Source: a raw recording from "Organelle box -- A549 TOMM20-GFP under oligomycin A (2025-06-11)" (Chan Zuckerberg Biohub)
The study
Live, uninfected A549 human lung adenocarcinoma cells, endogenously GFP-tagged at TOMM20 (mitochondrial outer membrane), were given oligomycin A (0.5 or 5 uM), which blocks mitochondrial ATP synthase, or DMSO vehicle, 3 h or 21 h before the first frame. There is one well per condition, with nine fields each.

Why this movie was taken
It is one vehicle-control field (well 04, DMSO 3 h before the first frame), for comparison with the oligomycin wells. Top left: TOMM20-GFP. Top right: brightfield, one plane. Bottom left: nuclear stain (DAPI channel). Bottom right: merge, GFP green and nuclear stain magenta. Only 3 frames, at 3, 4 and 5 h after treatment; cells can move, divide or detach unseen between them. Spinning-disk confocal, 0.349 µm per pixel. GFP is a maximum projection that may not span the whole cell depth. Fluorescence is reduced in size, with gamma 0.7 and fixed contrast; the brightest parts can saturate. Bleaching, drift and focus are uncorrected. Fields of a well may overlap and are not independent replicates. The field was not chosen for what it shows.

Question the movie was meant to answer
In vehicle-treated cells, do the mitochondrial network, cell shape and nuclei change or stay the same over these three time points, as a baseline for oligomycin A?

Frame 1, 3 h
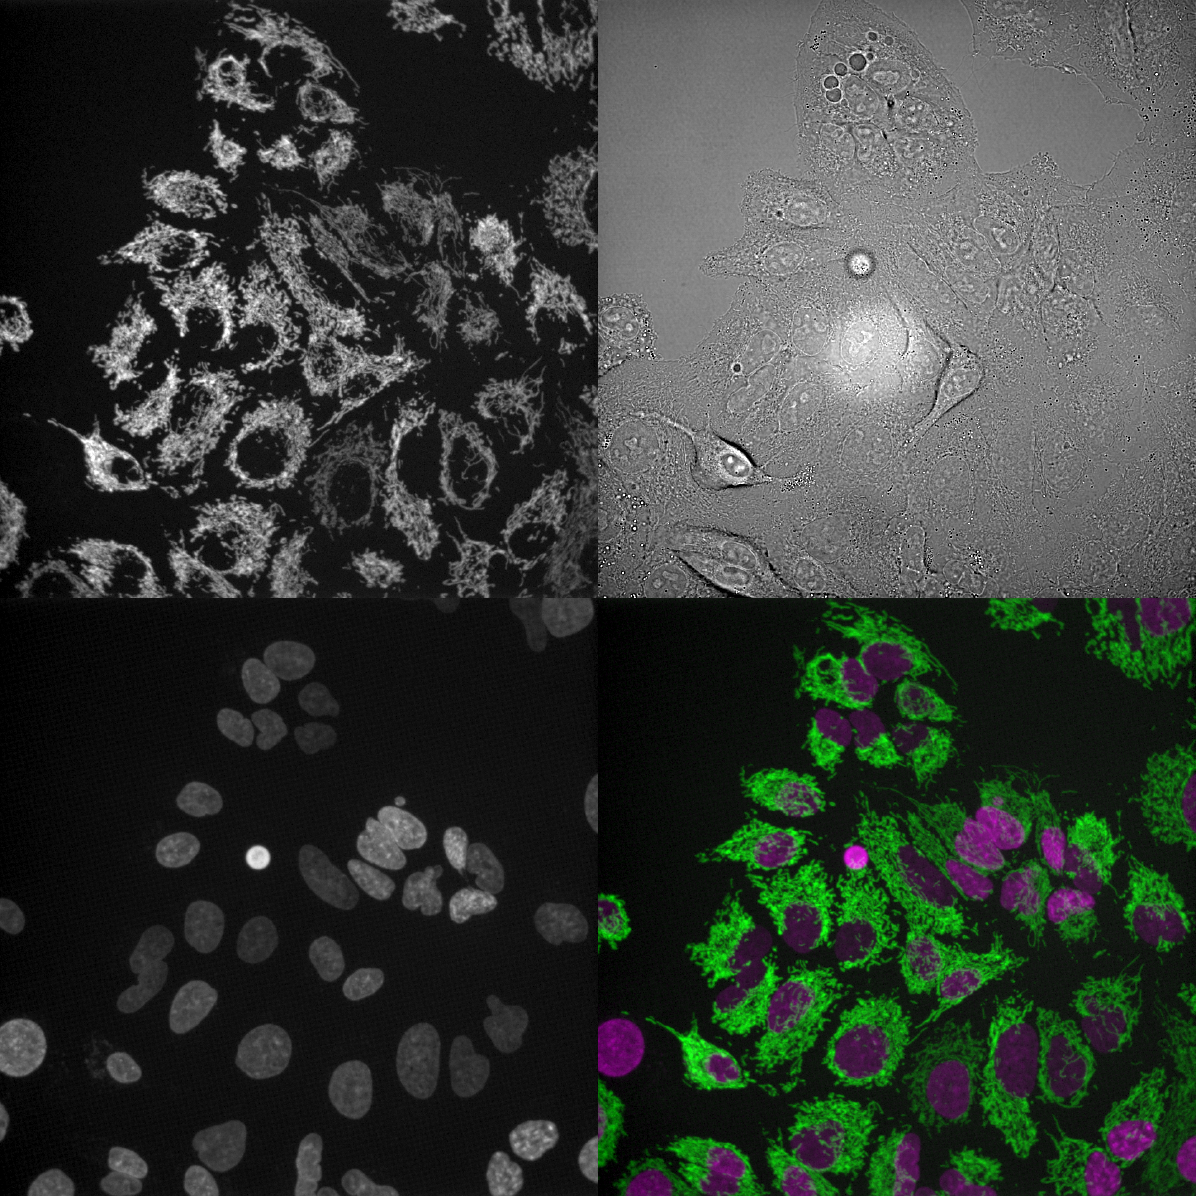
A549 lung carcinoma cells carry their mitochondria as a network that fusion and fission continually remodel and that microtubules help spread. TOMM20, a receptor of the outer-membrane protein import complex, marks its outline but does not report ATP production or membrane potential. Normally, respiration pumps protons out of the matrix and their return through ATP synthase makes ATP. Oligomycin blocks that return and, in other work, can promote fission; these cells received only DMSO, so they define how much the network varies without the block.

At 3 h most cells are flat and well spread in loose islands, with TOMM20-marked threads and short rods dense around the nucleus and thinning toward the edge, so there is no wholesale fragmentation. The population is already mixed: one cluster combines dimmer TOMM20 with brighter nuclear stain, and a cell at the left margin has a large nucleus but almost no TOMM20, perhaps because it expresses little of the tagged protein. A narrow cell with long processes packs its mitochondria tightly. Nuclei look interphase, some lobed, with no clear mitotic figures. A small, round, intensely stained body without TOMM20, refractile in brightfield, is probably a dead cell's condensed remnant, so some death may predate the first frame.

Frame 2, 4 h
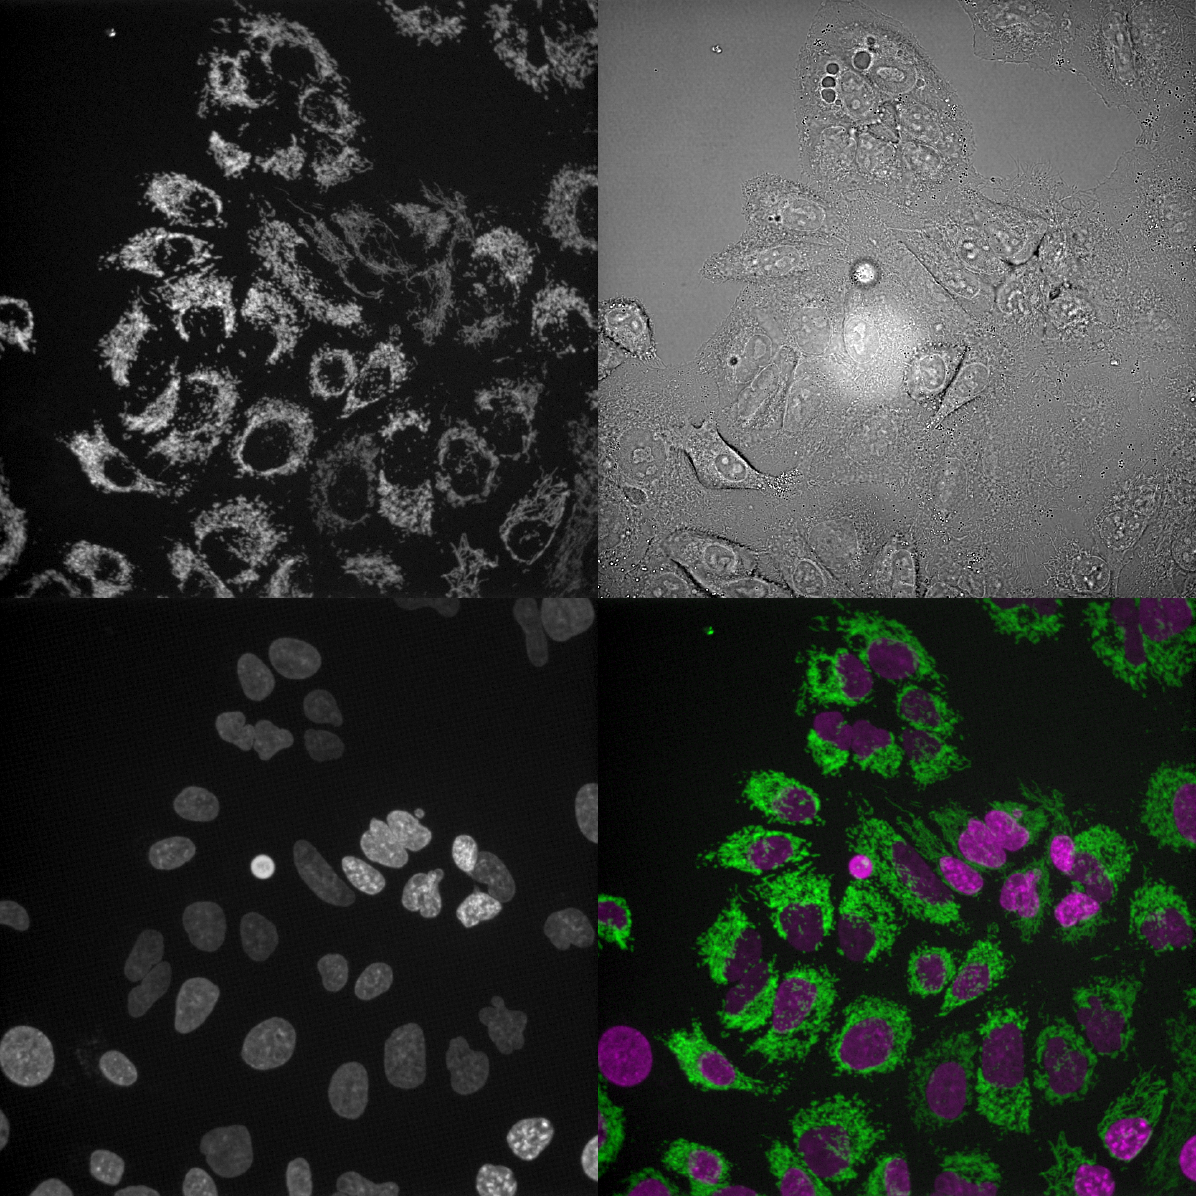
Even without oligomycin, the mitochondrial network in many cells shifts partway toward fission, or away from fusion. Many threads and rods seen at 3 h are now shorter rods and grains, often drawn closer around the nucleus with loose pieces beyond; continuous stretches shorten by roughly 10-25% outside the dim-TOMM20 cluster. That bright-nucleus cluster keeps long threads, as does a bright-nucleus cell near the lower right, so cells appear to differ in sensitivity to a shared stress, perhaps light exposure or handling; vehicle alone cannot be ruled out. TOMM20 signal over the field falls by about a quarter, which bleaching or mitochondria leaving the imaged depth could explain, so it is not evidence of mitochondrial loss. TOMM20 cannot show whether ATP or membrane potential fell.

Some cells also retract: the narrow cell loses its longer process, and two central neighbours pull in to compact shapes. Several already bright nuclei in the cluster gain about 40-100% more total DNA stain and look more speckled while their area hardly changes. They have therefore probably taken up or retained more dye, since chromatin compaction alone should not raise the total that much. Nuclei in most other cells change little. No mitosis or clear new death is visible.

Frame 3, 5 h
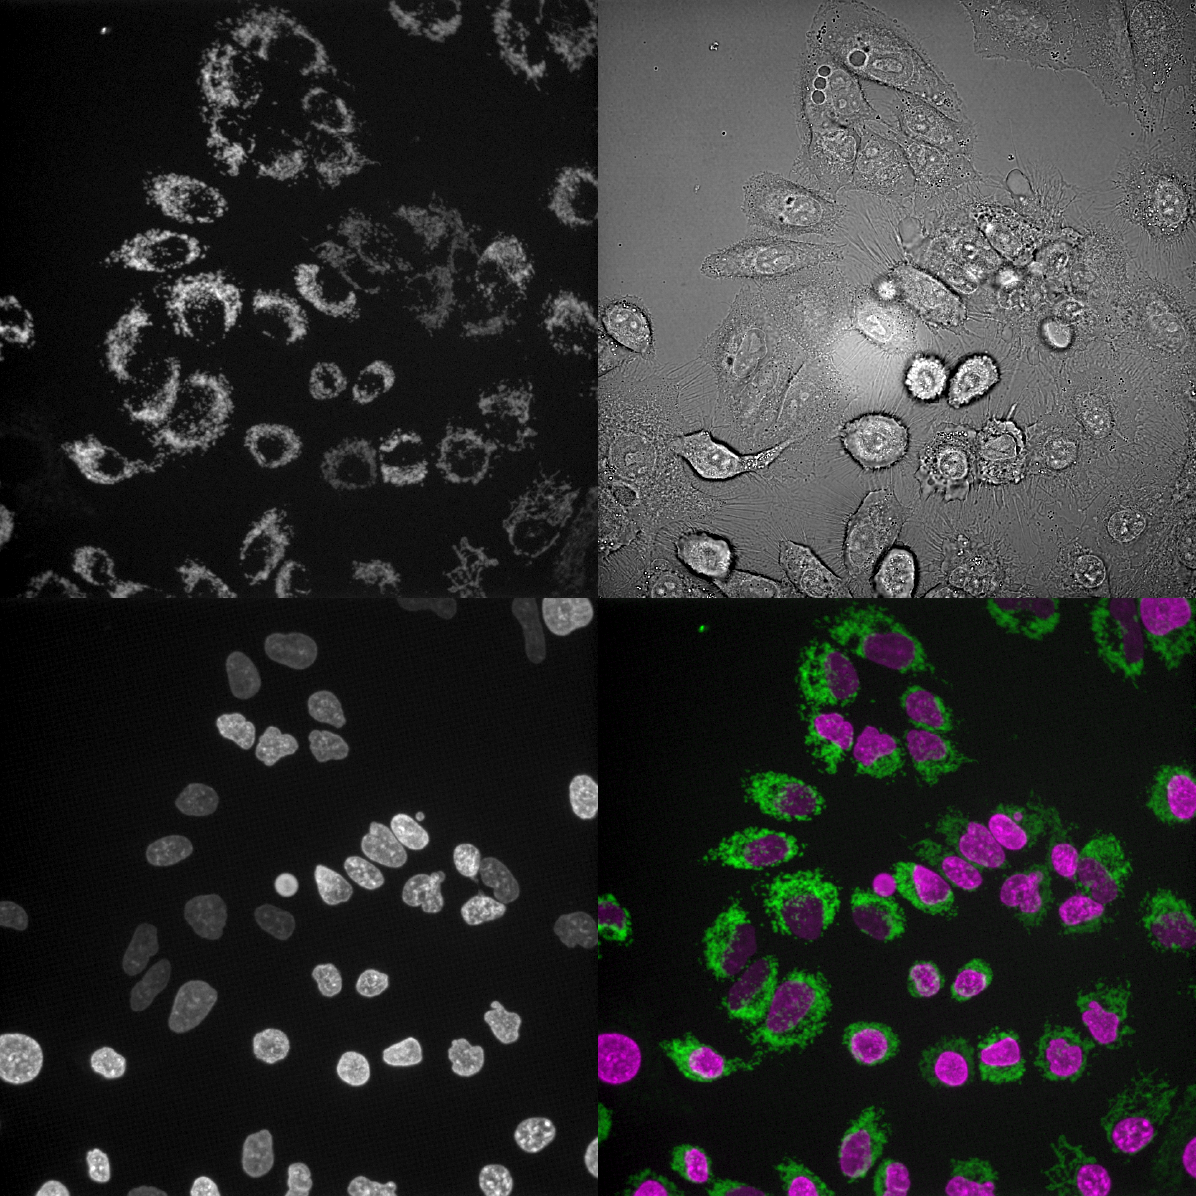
Many vehicle-treated cells are now contracting and look injured, so stress without oligomycin has spread beyond mitochondria. In the central and lower cells the edges pull in, leaving thin retraction fibres on the substrate, and several bodies round up with ruffled or blebbed margins; smooth balloon-like blebs stand out beside the dim-TOMM20 cluster. Mitochondria in contracted cells crowd around the nucleus as grains and short pieces. The cluster has lost most of its long threads too, so it was probably slower to change at 4 h rather than resistant.

Nuclei in the most contracted cells lose roughly a third to over half of their projected area in this hour, and most more than double their total DNA stain. Compaction alone would make the same stain denser, so these nuclei have probably gained dye through faster entry or weaker export. Four nuclei in the upper island support this: their stain roughly triples or quadruples with almost no change in area, in cells that remain flat. The cluster nuclei that brightened by 4 h have stopped gaining stain. Chromosomes are not visible, so this is not mitotic rounding, and without nuclear fragmentation apoptosis is unproven. Most left-centre cells stay flat with dim nuclei of steady stain, although the narrow cell's nucleus brightens. Light damage sensitised by the DNA dye is one plausible cause, but untested here. This baseline drifts, so oligomycin wells need time-matched controls.

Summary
A549 cells keep a mitochondrial network by balancing fusion and fission, and they stay flat through adhesions and actomyosin tension. TOMM20-GFP outlines that network but does not measure ATP production. At 3 h after DMSO, most cells are spread and carry threads and rods, although TOMM20 level and nuclear stain already vary. By 4 h many networks have shortened toward rods and grains nearer the nucleus, while several cells with bright nuclei keep long threads; a few cells retract, and several bright cluster nuclei gain stain without shrinking. By 5 h central and lower cells have contracted or rounded, leaving retraction fibres, and their nuclei are smaller and much brighter. Four flat cells in the upper island also gain three to four times as much nuclear stain, so dye gain and nuclear shrinkage are separable. Most left-centre cells have grainy mitochondria yet remain flat with dim nuclei. Network breakup often comes before contraction, but the order differs: the central pair shortens its network and retracts within the same hour, and the cluster gains dye before losing threads. This fits a progressive, uneven stress without showing what causes what. Light exposure, handling or loss of environmental control could contribute. Neither chromosomes of dividing cells nor definite apoptotic fragmentation is visible.

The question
This vehicle field changes rather than stays the same. The mitochondrial network shortens moderately between 3 and 4 h; cell contraction and nuclear shrinkage are limited at 4 h and marked by 5 h. TOMM20 signal falls to about half by 5 h, but bleaching and rounding beyond the imaged depth prevent reading that as lost mitochondria. The 3 h frame is the least altered state, but it is not proven to be unstressed. Other fields of this well drift too, unevenly: one rounds up strongly, another stays mostly flat. A field given DMSO 21 h before imaging began shows shorter mitochondria over time and a few brighter nuclei with little rounding. By contrast, a field with 5 uM oligomycin is already grainy at 3 h and most of its cells shrink with large clear blebs by 5 h. An oligomycin effect must exceed the vehicle drift at matched times and imaging exposure; without unimaged cells the cause of the drift remains open.

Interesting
First, cells with bright nuclei near the lower right keep recognisable threads at 4 h, and some still do at 5 h, while many dim-nucleus cells fragment earlier. If stain brightness tracks dye load, this weakens a simple dye-plus-light explanation. On the other hand, a neighbouring field re-images nearly half of this one, including much of the contracting region, so light dose is probably uneven; contraction is not confined to that overlap. Confidence is moderate; compare dye-free cells and graded light doses, tracking each cell.

Second, bright nuclei and dim TOMM20 coincide in the cluster already present at 3 h. This could be a subclone, a different tagged-allele dose, or altered dye export: if the stain is Hoechst-like, ABCG2 can pump it out [PMC5381900], and a minority of A549 cells show verapamil-sensitive Hoechst exclusion [PMC6000669]. The pairing is clear, its cause uncertain; sort cells by GFP, genotype them, and repeat with a dye-efflux inhibitor and a fixed DNA stain.

Third, the large cell in the lower centre loses about half its nuclear area from 4 to 5 h, while four upper-island nuclei gain stain without shrinking. Lost spreading tension or water loss could shrink nuclei; a leakier membrane or failing ATP-driven export could raise dye. Both changes are clear, the mechanisms guesses; test with 3D volumes, myosin inhibition, osmolarity control, an efflux inhibitor, and caspase and membrane-integrity reporters.

